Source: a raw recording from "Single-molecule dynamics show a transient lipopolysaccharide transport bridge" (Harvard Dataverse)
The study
The authors label one subunit of the machine at a time (LptA, B, C, D or E) in bacteria, inferred to be live Escherichia coli, and film single molecules by TIRF, which lights only the cell side next to the coverslip. By general knowledge, these proteins carry LPS from the inner to the outer membrane.

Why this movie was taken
It is one of many recordings collected for tracking, with and without LpxC inhibition, which blocks LPS synthesis. According to the file name, these cells had inhibitor at half the MIC for 90 min (compound unknown). Yellow to white: labelled LptB, the cytoplasmic ATPase of the inner-membrane complex (subunit inferred from strain number; dye unknown). Blue: cell bodies from one phase-contrast still taken about 40 s earlier, repeated in every frame and possibly offset. Single panel, 30.7 µm wide, 0.080 µm per pixel; 150 frames, 0.10 s apart, 0 to 15.2 s, the start of a 51 s recording. No stimulus during filming. It is a spot-rich crop, lightly smoothed, background-subtracted, with fixed contrast and no bleach or drift correction. Spots can vanish by bleaching, blinking or leaving the lit zone; some may be dye on the glass.

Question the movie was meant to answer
How do labelled LptB molecules move when LPS synthesis is inhibited, compared with untreated cells?

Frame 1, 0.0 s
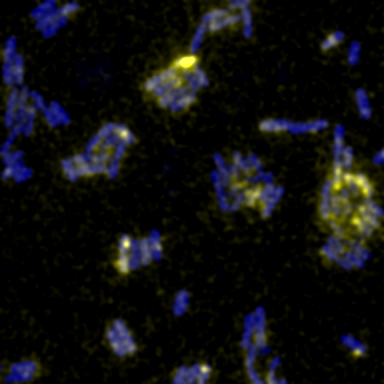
These clusters of rod-shaped bacteria, inferred to be *E. coli*, continually export LPS to their outer surface. In general, an LptB dimer on the cytoplasmic face of the inner membrane hydrolyses ATP to drive LptF and LptG, which pull LPS out of the membrane. LptC and LptA then pass it across the periplasm to LptD and LptE in the outer membrane. LptB should diffuse with its inner-membrane partners and slow down when a bridge tethers them to the outer membrane. LpxC catalyses the first committed step of lipid A synthesis, so partial inhibition should leave the machine less cargo; whether that frees or stalls LptB is what tracking can test.

After 90 min of treatment, the cells still lie as rods in compact microcolonies, with no obvious gross lysis. Labelled LptB signal overlaps many cells but varies widely: one microcolony is densely lit, while some neighbours are almost dark, probably reflecting differences in labelling, expression or contact with the lit zone. Overlapping molecules probably blur together where signal is dense, and the few discrete spots are easier to follow. The intense body at one microcolony's edge is too bright for a typical single molecule and may be an aggregate, a damaged cell or dye. One frame cannot reveal mobility.

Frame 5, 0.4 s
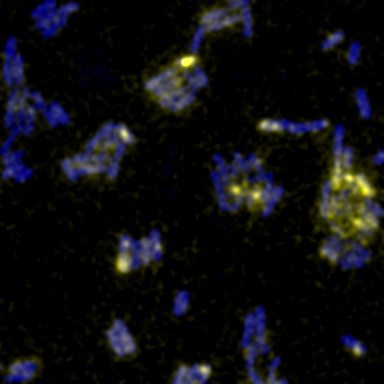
LptB seems to be a mix of mobile and longer-lasting populations, because its signal reshuffles inside cells that cannot grow or move appreciably in 0.4 s. In the leftmost rod of the small side-by-side cluster, the spot toward one end fades while signal near the opposite pole, already present, strengthens. That could be exchange along the membrane, but bleaching, blinking or overlapping molecules would look the same, so it is not a traceable journey. In the central microcolony, haze gives way to two sharper spots only in the last frame, too briefly to call capture.

Bright patches along the dense microcolony's rim, and one near a pole in the curved microcolony, stay roughly in place. These could be LptB in bridge-tethered complexes, though aggregates or crowding are equally possible. In general, membrane complexes move a few tenths of a micrometre in this time, while free cytoplasmic LptB would smear into haze. Any effect of scarce LPS needs longer tracks and untreated cells.

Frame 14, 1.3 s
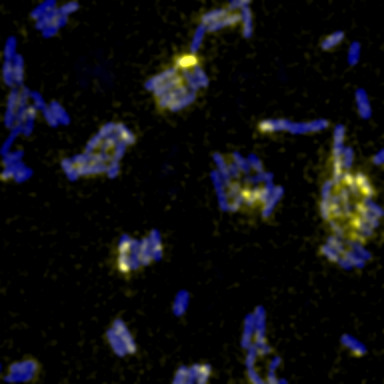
LptB keeps redistributing on a sub-second scale, while some sites stay occupied far longer. In the central microcolony, the two sharp spots dissolve into haze by 0.5 s, but one position lights again at 0.6 s, and a point between the two flickers from 0.7 s to become the brightest at 1.3 s. Mobile molecules passing or overlapping would do this, as would blinking; return to the same positions also leaves room for favoured sites.

Two isolated spots are easier to read. In the bottom-edge cluster, LptB near one rod's pole has kept its place within about 0.03 µm since the recording began, and a polar spot in the short isolated cell beyond the dense microcolony flickers in place. A freely diffusing membrane complex would typically wander about half a micrometre in this time, so both are probably confined, by a bridge, an aggregate or adhering dye. Patches along the dense microcolony's rim also persist, but crowded molecules replacing one another could look equally still.

In the leftmost rod of the side-by-side cluster, both ends are lit together by 1.0 s. This weakens the earlier suggestion of exchange between poles and points to at least two molecules or groups. The long isolated rod dims at one pole, then brightens there again at 1.3 s, as expected from blinking or return.

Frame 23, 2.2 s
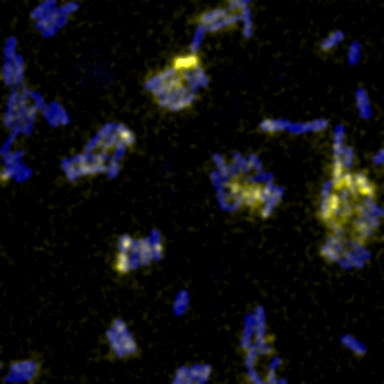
LptB's clearest isolated spot now goes dark. In the bottom-edge cluster, the spot near one rod's pole holds its place and stays bright through 1.3 s, then falls to haze by 1.4 s. Loss in a single 0.1 s step is typical of one emitter bleaching or blinking off, though departure from the lit zone could look the same. The polar spot in the short isolated cell fades more raggedly from 1.6 s and is dark by 2.0 s.

In the dense microcolony, occupancy turns over at some sites but not others, so its rim is not uniformly stable. The patches on its upper side stay lit, flickering in shape, whereas the site lower down on the side away from the central microcolony, still bright at 1.8 s, dims at 1.9 s and is lost in haze by 2.2 s. On the opposite flank, LptB signal builds from about 1.6 s, tightens into a spot at 1.9 to 2.0 s, then spreads into a streak. A molecule pausing and moving off along the membrane would look like this, but so would several overlapping molecules.

In the central microcolony, bright points rearrange almost every frame, again favouring mobile LptB. By contrast, the near-pole site in the curved microcolony remains occupied and ends brighter, suggesting retention there, by bridge tethering, aggregation or repeated replacement.

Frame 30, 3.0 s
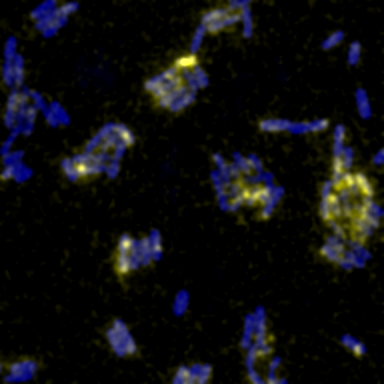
LptB signal returns to the pole of the short isolated cell beyond the lower end of the dense microcolony, where a spot had faded by 2.0 s. It is clear there again from 2.7 to 3.0 s, with flicker. Bleaching cannot create a signal, so either the dye recovered from a dark state or LptB diffused back into the lit zone. Return to the same pole fits a blinking, confined molecule or repeated visits to one end, but the stay is too short and faint to show bridge tethering. In the long isolated rod, a weak spot at the right tip strengthens from 2.7 s and holds through 3.0 s.

In the dense microcolony, the flank streak facing the central microcolony tightens into one bright spot at 2.6 s, dims at 2.8 s and is lit again by 3.0 s, so LptB reoccupies or flickers at this site rather than leaving it. The patch on the opposite upper shoulder stays lit, still consistent with retention or rapid replacement. In the curved microcolony, a site near the other end sharpens by 3.0 s while the near-pole site flickers but remains occupied.

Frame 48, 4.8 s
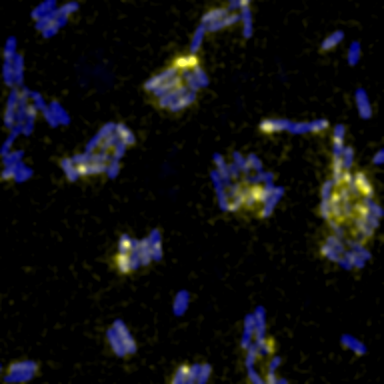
LptB now shows both brief and longer stays in places where signal is sparse enough to interpret. In the small cluster at the bottom edge of the field, a new spot comes on abruptly at about 3.7 s, in a different rod from the earlier one, and holds its position to within about 0.1 µm through 4.8 s. A freely diffusing membrane complex would typically wander several tenths of a micrometre in that time, so this LptB is probably confined. A bridge to the outer membrane would do this, but an aggregate or adhering dye could look the same. The spot at the long isolated rod's right tip also stays in place throughout.

By contrast, the polar spot in the short isolated cell is faint by 3.3 s and shows no clear return by 4.8 s; LptB may have left the lit zone or its dye bleached. The long isolated rod's left pole gains signal, peaking at 4.7 s.

In the dense microcolony, the flank facing the central microcolony carries two sharp spots around 3.9 s. The lower weakens by 4.2 s, while the upper flickers but remains occupied, as does the opposite upper shoulder. The curved microcolony's near-pole site dims around 3.6 s, then recovers, fitting blinking or replacement.

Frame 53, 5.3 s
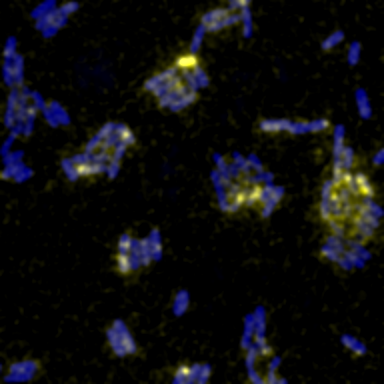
LptB keeps exchanging at most sites while a few stay occupied. In the long isolated rod, the bright signal at the left pole at 4.8 s drops within 0.1 s, partly recovers at 5.1 s, and by 5.3 s is faint and spread along that half of the cell. Mobile LptB leaving the pole along the membrane would produce this, but loss of one bright molecule by bleaching or blinking, leaving a dimmer pool of others, fits as well. The spot at the opposite tip meanwhile stays in place.

The spot in the small cluster at the bottom edge persists through 5.3 s, extending its stay to about 1.6 s. That strengthens the case for confinement, but not for a bridge over an aggregate or stuck dye. In the central microcolony, a spot comes on at 4.9 s and holds its position to 5.3 s.

The dense microcolony's upper shoulder also stays lit, and a spot on the flank facing the central microcolony peaks at 4.9 s, then dims at 5.0 s but remains in place. Brightness there changes faster than position, which suits flicker or several overlapping molecules better than exchange of one for another.

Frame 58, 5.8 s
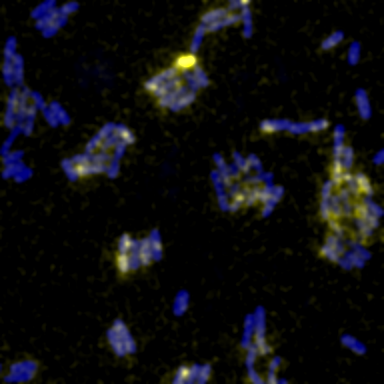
LptB stays in some places for seconds, but the dense microcolony's long-occupied upper shoulder now loses part of its signal. Two adjoining bright points there persist through most of the interval, then the one farther down that side fades from 5.7 s while the other only flickers. That stepwise change suggests the shoulder holds separate labelled molecules or groups, one of which bleached, blinked or left. On the flank facing the central microcolony, the spot that had flickered in place since about 3.5 s is still bright at 5.6 s and dark by 5.8 s, an abrupt end that also fits bleaching, a dark state or departure.

In the central microcolony, one of two neighbouring bright patches breaks up by 5.6 s, while the other, lit since 4.9 s, keeps its place and dims only at 5.8 s, again showing that neighbouring sites turn over independently. In the long isolated rod, LptB signal gathers again at the previously bright left pole at 5.8 s, so permanent bleaching alone cannot explain the earlier dimming; return by diffusion, or blinking, fits better.

The spot in the bottom-edge cluster has now held for about 2.1 s, further favouring confinement without identifying its cause.

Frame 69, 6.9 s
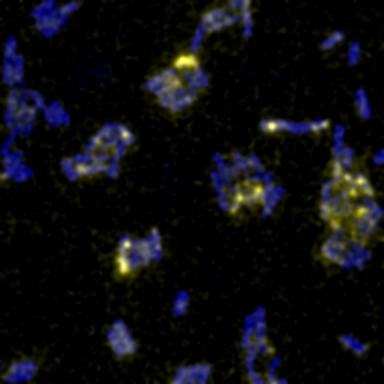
LptB at an isolated site switches off and on in place before it goes dark. In the bottom-edge cluster, the spot vanishes at 6.0 s, returns at essentially the same position by 6.2 s and is lost by 6.8 s. Blinking of a confined molecule explains this more simply than exact return by diffusion, although replacement at a favoured site remains possible. The final loss may be bleaching, a longer dark state or departure, so about 3 s is not a measured binding time. The central microcolony's held spot behaves alike, dark at 6.3 to 6.4 s and back at the same place by 6.6 s.

In the long isolated rod, LptB signal at the left pole spreads around 6.5 s, then concentrates several tenths of a micrometre inward by 6.7 to 6.9 s. One molecule moving slowly along the membrane, or a different one arriving, would fit. In the side-by-side cluster, a spot appears at the rightmost rod's upper tip from 6.7 s.

In the dense microcolony, the upper shoulder keeps one bright point while the point farther down stays pale, supporting separate loss of one group. Two interior sites light up from about 6.1 and 6.4 s and hold.

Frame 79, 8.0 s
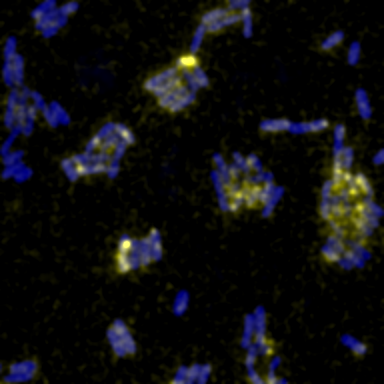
LptB keeps shifting between brief concentration and spread along the membrane at the long isolated rod's left end. Signal there is bright through 7.2 s, dims at 7.4 s, recovers by 7.7 s and is faint at 8.0 s. The recovery rules out permanent bleaching as the sole cause of the 7.4 s dip; blinking, or exchange of mobile LptB with the same pole, could produce it. The other end of the same rod differs: two points, at the tip and about 0.8 µm inward, keep their places throughout, so confined LptB lies in the same rod as signal that moves or exchanges.

In the central microcolony, the spot first lit at 4.9 s stays at one position through 7.7 s and is gone by about 8.0 s, while a second, at the edge of the group, strengthens by 7.6 s. With one short dark interval, the first lasted nearly 3 s, so confinement is likely, though replacement is not excluded. LptB also gathers at the edge of the rods below the dense microcolony around 7.4 to 7.7 s, then spreads, showing short residence. The dense microcolony's upper shoulder stays occupied but grows less sharp.

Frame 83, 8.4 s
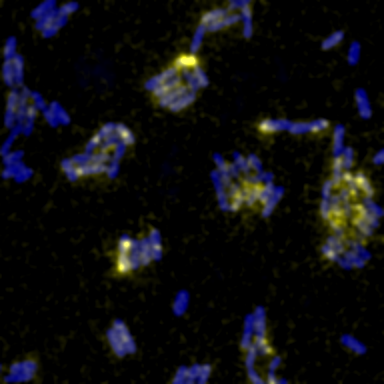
LptB reappears at the left end of the long isolated rod, so the loss at 8.0 s did not leave that end permanently dark, as complete bleaching would have. A spot stands slightly inside the pole at 8.1 s, blurs at 8.2 s, sharpens at almost the same place at 8.3 s, then signal lies about half a micrometre away at the tip by 8.4 s. That is a long step in 0.1 s for a typical membrane complex, so fast movement is possible, but one molecule dimming as another lights up is at least as likely.

At the rod's opposite end, the two held points blur at 8.2 s but are back in place at 8.3 and 8.4 s. The one at the tip has now been there for more than 5 s and the inner one for about 3 s, so flicker of confined LptB fits better than a brief stop.

In the dense microcolony, LptB at an interior site occupied since about 6.1 s is sharpest from 8.1 to 8.3 s, then dims without vanishing, while the upper shoulder stays occupied. Crowding still prevents calling either a bridge.

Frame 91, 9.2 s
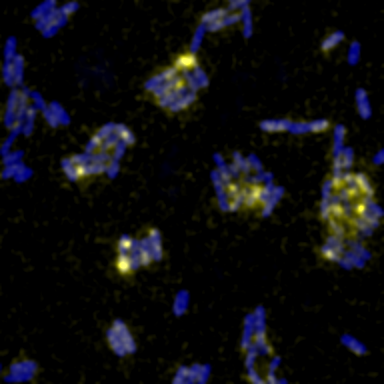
LptB is held at several sites for most of this second while neighbouring molecules keep exchanging. In the central microcolony, signal concentrates on the side facing the dense microcolony at 8.8 s, stays through 9.1 s and weakens by 9.2 s, while a smaller spot across the same group remains near one position from 8.5 s. A slowed LptB complex could do this, but overlapping molecules could too.

At the edge of the rods below the dense microcolony, LptB occupies almost the same place throughout. The short residence inferred there at 7.4 to 7.7 s therefore does not describe this site generally; repeated capture, replacement or blinking are all possible.

Inside the dense microcolony, one spot sharp until 8.9 s gives way to haze, whereas another dims at 9.1 s and returns brighter in place at 9.2 s, fitting flicker or a new arrival. The long rod's left end fades, briefly recovers at 8.9 s, then dims again. None of these stays identifies a bridge.

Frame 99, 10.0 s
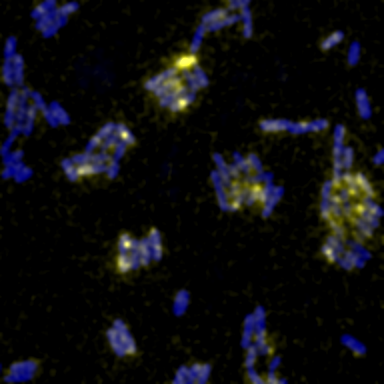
LptB newly occupies one edge of the microcolony bearing the intense body, at the end opposite it. The spot is at most faint at 9.3 s, clear by 9.5 s and stays near one position through 10.0 s. Arrival from outside the lit zone or recovery of a dark dye, followed by slow movement, would explain this, but half a second is too short to infer bridge tethering.

In the long isolated rod, the spot at the right tip, in place for nearly 7 s, drops out at 9.5 s, and another lights up about 1.7 µm inward from 9.6 s and is steady by 10.0 s. At 9.6 s two inward points are lit together, and a molecule held that long would have to cross the gap within about 0.1 s, so separate molecules fit better than one journey.

In the side-by-side cluster, signal at the leftmost rod's lower pole weakens while the upper site remains, again indicating independent groups. Inside the dense microcolony, the spot that had brightened at 9.2 s stays in place, strongest at 9.6 s, while its neighbour is sharp only until 9.5 s. Retention of one group beside rapid turnover of another fits, though crowding still permits replacement.

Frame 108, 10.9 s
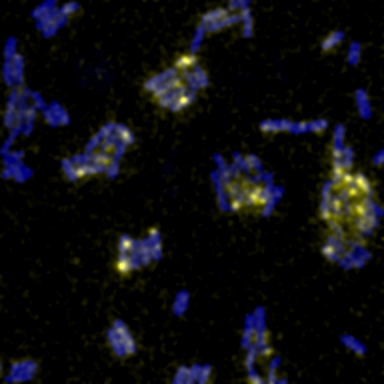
LptB shows more second-scale stays in this interval, now in two better-isolated places. In the long isolated rod, the spot about 1.7 µm in from the right tip keeps its position to within about 0.04 µm from 10.0 to 10.9 s, with some flicker. A freely diffusing membrane complex would typically wander several tenths of a micrometre in that time, so confinement is likely; a bridge, an aggregate or, less likely for a spot that appeared mid-recording, adhering dye could hold it. In the microcolony bearing the intense body, the spot that arrived by 9.5 s is still visible after about 1.4 s but has crept roughly 0.3 µm along the edge. That LptB is slow rather than fixed, or a second molecule has taken over close by.

In the central microcolony, one small edge spot stays put while the larger neighbouring patch rearranges repeatedly, so held and mobile LptB probably coexist there. In the side-by-side cluster, the leftmost rod's lower pole brightens again by 10.2 s and stays lit apart from a dip at 10.5 s, so its weakening at 10.0 s was not a lasting loss. The intense body fluctuates and ends dimmer, which one interval cannot distinguish from bleaching.

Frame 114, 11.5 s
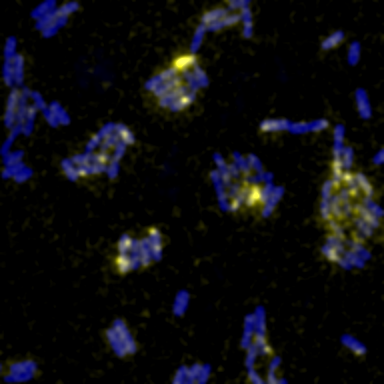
LptB disappears abruptly from the dense microcolony's upper shoulder, its longest-occupied site. The remaining bright point there lasts through 11.4 s and is a pale streak by 11.5 s, while a long-held interior spot fades over the same frames, from 11.3 s. A fall completed within about 0.1 s is what one emitter, or a tight group leaving together, would give, rather than several molecules lost one by one; a dark state is not yet excluded.

In the central microcolony, LptB signal concentrates into one point at 11.0 s, spreads by 11.1 s and gathers nearby by 11.5 s, beside a small edge spot that stays in place. This again fits mobile molecules overlapping near a held group.

The long rod's inward spot is last clear at 11.2 s, making its stay about 1.6 s, and signal strengthens at the opposite end. Different molecules explain this better than such a long journey.

The intense body brightens again from 11.0 s, so its earlier dimming was not simply bleaching. The spot opposite it has now lasted about 2 s and shifts little here after its earlier creep, consistent with slowed or confined LptB.

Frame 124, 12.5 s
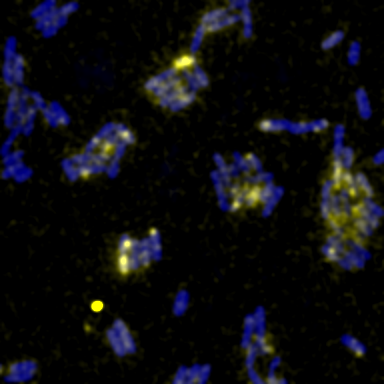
LptB confinement ends at one site and continues at others. In the microcolony bearing the intense body, the spot opposite it lasts through 12.0 s and is gone by 12.2 s, a visible stay of about 2.5 s. Bleaching, a dark state or departure could each end it, so this is not a measured bridge lifetime.

In the side-by-side cluster, LptB stays at the leftmost rod's upper site, while its lower-pole patch resolves into two points by 12.3 s and stretches inward by 12.5 s, showing that several molecules share that pole. In the central microcolony, the bright point disperses by 11.7 s, but the small edge spot persists beside it. The dense microcolony's upper shoulder stays pale for this whole second, favouring real loss of labelled LptB there.

The very bright disc at 12.5 s lies away from any mapped cell and far outshines typical LptB spots; it is probably a detector hit, or drifting debris or a dye clump. A faint spot was nearby at 12.3 s, but one frame cannot link them.

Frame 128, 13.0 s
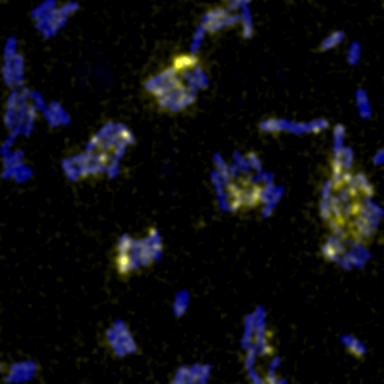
LptB at the leftmost rod's upper site in the side-by-side cluster gives way while the group near the lower pole holds. The upper spot is strong through 12.6 s, weakens at 12.8 s and is diffuse by 13.0 s. Bleaching, a dark state or departure along the membrane could cause this. The lower group narrows from two points to one compact spot slightly inside the pole, fitting loss or regrouping of molecules around a retained one. LptB at the upper tip of the rightmost rod also stays put; it has kept that position to within about 0.05 µm since 6.7 s, so it has probably been confined there for some 6 s.

In the curved microcolony, the near-pole site remains occupied, while an interior spot fades after 12.6 s and another stands nearly 1 µm away from 12.8 s. Separate molecules explain this more simply than one such jump.

The very bright disc is gone by 12.6 s, favouring a detector hit. The faint off-cell spot stays in place to 12.8 s, so it is unrelated and probably dye on the glass.

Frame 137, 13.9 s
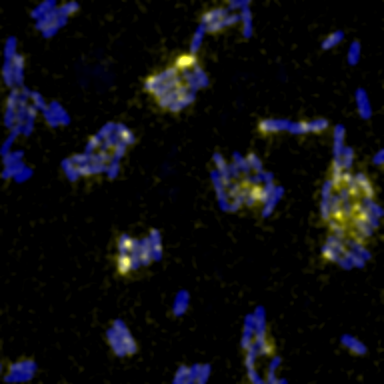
LptB is lost from the central microcolony's edge, one of its steadiest sites. The small spot there, in one place since about 7.6 s, is bright at 13.5 s, halves at 13.6 s and is gone by 13.7 s. After some 6 s in place, bleaching, a dark state or release from a confined position would each look like this.

In the side-by-side cluster, LptB returns where it had seemed lost: the leftmost rod's upper site, diffuse at 13.0 s, is a clear spot again by 13.5 s and bright at 13.9 s. Permanent bleaching of everything there is therefore excluded; blinking or a new arrival fits. The lower-pole group stays lit throughout. In the short isolated cell beyond the dense microcolony, a spot near one pole is clear through 13.2 s and gone by 13.5 s; as at 3 s, LptB may have bleached, blinked or left the lit zone.

In the long isolated rod, the inward spot brightens again from about 13.5 s, within 0.1 µm of where LptB sat from 9.6 to 11.2 s, and stays through 13.9 s. Reuse of the same place suggests a molecule waking from a dark state or a favoured site. In the dense microcolony, an interior spot sharpens by 13.5 s and also holds.

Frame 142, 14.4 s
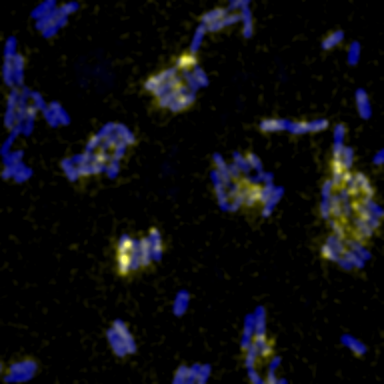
LptB's longest-occupied site, near the pole in the curved microcolony, now goes dark: it stays bright through 14.1 s, fades at 14.2 s and is lost in haze by 14.3 s. Signal had kept its position there to within about 0.04 µm for 14 s, so this LptB was confined, or dye was stuck. Bleaching, a dark state or departure fits the loss, and earlier recoveries mean it may not be lasting.

In the dense microcolony, the interior spots that seemed held at 13.9 s break up by about 14.2 s, while LptB gathers at the narrow upper end by 14.4 s. Exchange among overlapping molecules is the simplest reading. At the edge of the rods below, LptB holds its position but changes in brightness.

In the long rod, the inward spot dims at 14.0 s, then stays bright through 14.4 s, about 0.9 s in place. In the microcolony bearing the intense body, a spot relights at 14.1 to 14.4 s close to where LptB was lost at 12 s, fitting dye recovery or a new arrival at a favoured site. In the side-by-side cluster, LptB reoccupies the rightmost rod's upper tip from 14.2 s, suggesting return or dye recovery, while signal in the leftmost rod extends between its two sites.

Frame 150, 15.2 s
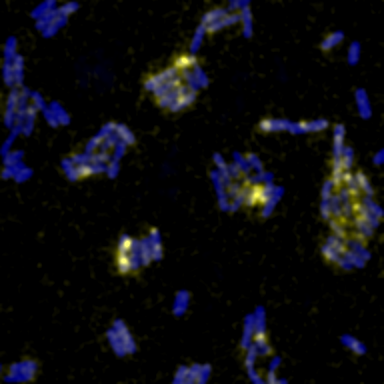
LptB ends this excerpt still split between longer stays and rapid exchange. In the long isolated rod, the inward spot remains in place through 15.2 s, about 1.7 s after it reappeared, so its dip at 14.0 s was a flicker rather than the end of its stay. This strengthens the case for a confined complex, although a bridge is still only one possible cause. LptB signal at the opposite pole rises to a peak at 14.9 s and drops by 15.1 s, fitting brief overlap or blinking.

In the central microcolony, LptB concentrates on the side facing the dense microcolony from 14.7 s, stretches into two adjoining points at 14.9 s and stays bright, suggesting several molecules sharing a favoured or crowded region. The dense microcolony's narrow upper end, brightest at 14.9 s, weakens by 15.1 s. In the side-by-side cluster, both sites in the leftmost rod remain lit, as does the rightmost rod's upper tip. The curved microcolony's near-pole site has not recovered, which favours bleaching or departure over a brief blink.

Under partial LpxC inhibition, then, LptB is neither uniformly free nor uniformly stalled; whether the treatment shifts the balance needs untreated tracks.

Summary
In general, LptB powers LPS extraction at the inner membrane, and a protein bridge carries LPS to the outer membrane. Complexes joined to a bridge should move less than free ones; in E. coli, inner-membrane TolA takes on the low mobility of outer-membrane proteins when a colicin links the two membranes (PMC5852019). After 90 min of partial LpxC inhibition, LptB showed both rapid exchange and long stays throughout the 15.2 s. Signal rearranged within tenths of a second in parts of the central microcolony and in the left half of the long isolated rod. Elsewhere, spots kept their positions for seconds: the curved microcolony's near-pole site to 14.1 s, the dense microcolony's upper shoulder to 11.4 s, the long rod's right tip from 2.7 to 9.4 s, the rightmost rod's tip in the side-by-side cluster from 6.7 s, the central microcolony's edge from 7.6 to 13.5 s, and the bottom-edge cluster from 3.7 to 6.7 s with one dark interval. Several ended abruptly, as bleaching or a dark state would, and others dimmed and recovered in place, so these stays are not bridge lifetimes.

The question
This movie answers the question only partly. Under inhibition, LptB looks like a mixture: some molecules probably diffuse while others are confined for seconds. The best evidence for confinement is the isolated spots, such as the near-pole site (within about 0.04 µm for 14 s) and the long rod's right tip; the spot opposite the intense body (9.5 to 12.0 s) instead crept about 0.3 µm. Bridges, aggregates and stuck dye could all hold a spot. The comparison with untreated cells is not answered. In a rough check, spot-scale brightness kept 0.43 to 0.45 of its frame-to-frame correlation after 1 s in three inhibited recordings, and 0.36 and 0.53 in two untreated ones, so these fields do not separate the conditions; they also differ in cell density and off-cell spots. At the full MIC, an LpxC inhibitor causes loss of LptA and LptD (PMC8727689), so fewer bridges would be expected. Testing that needs diffusion coefficients and bound fractions from many tracks, with bleaching controls.

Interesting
1. Labelled LptB differs greatly between cells: the dense microcolony is rich in signal, while a few short single rods stay nearly dark. Expression, labelling or contact with the lit zone could differ. I am sure of the pattern, not its cause. Whole-cell imaging beside a constitutive marker, or an LptB immunoblot, would help separate these.

2. In the long isolated rod, the left half carries shifting signal while the right half carries spots fixed at three positions, one of them occupied from 9.6 to 11.2 s and again from about 13.5 s. It could reflect favoured sites, blinking, or two daughter cells with different contact or labelling. The pattern is clear; its cause is not. A membrane or septum marker and LptD co-imaging would test it.

3. The intense body appears as two adjoining points at 4.8 s and is smaller and dimmer at 15.2 s, so it probably contains several emitters. It could be an aggregate, a damaged cell or trapped dye. I am fairly sure it is not one molecule, though its display is saturated. A viability stain and a dye-only control without tagged LptB would narrow this.

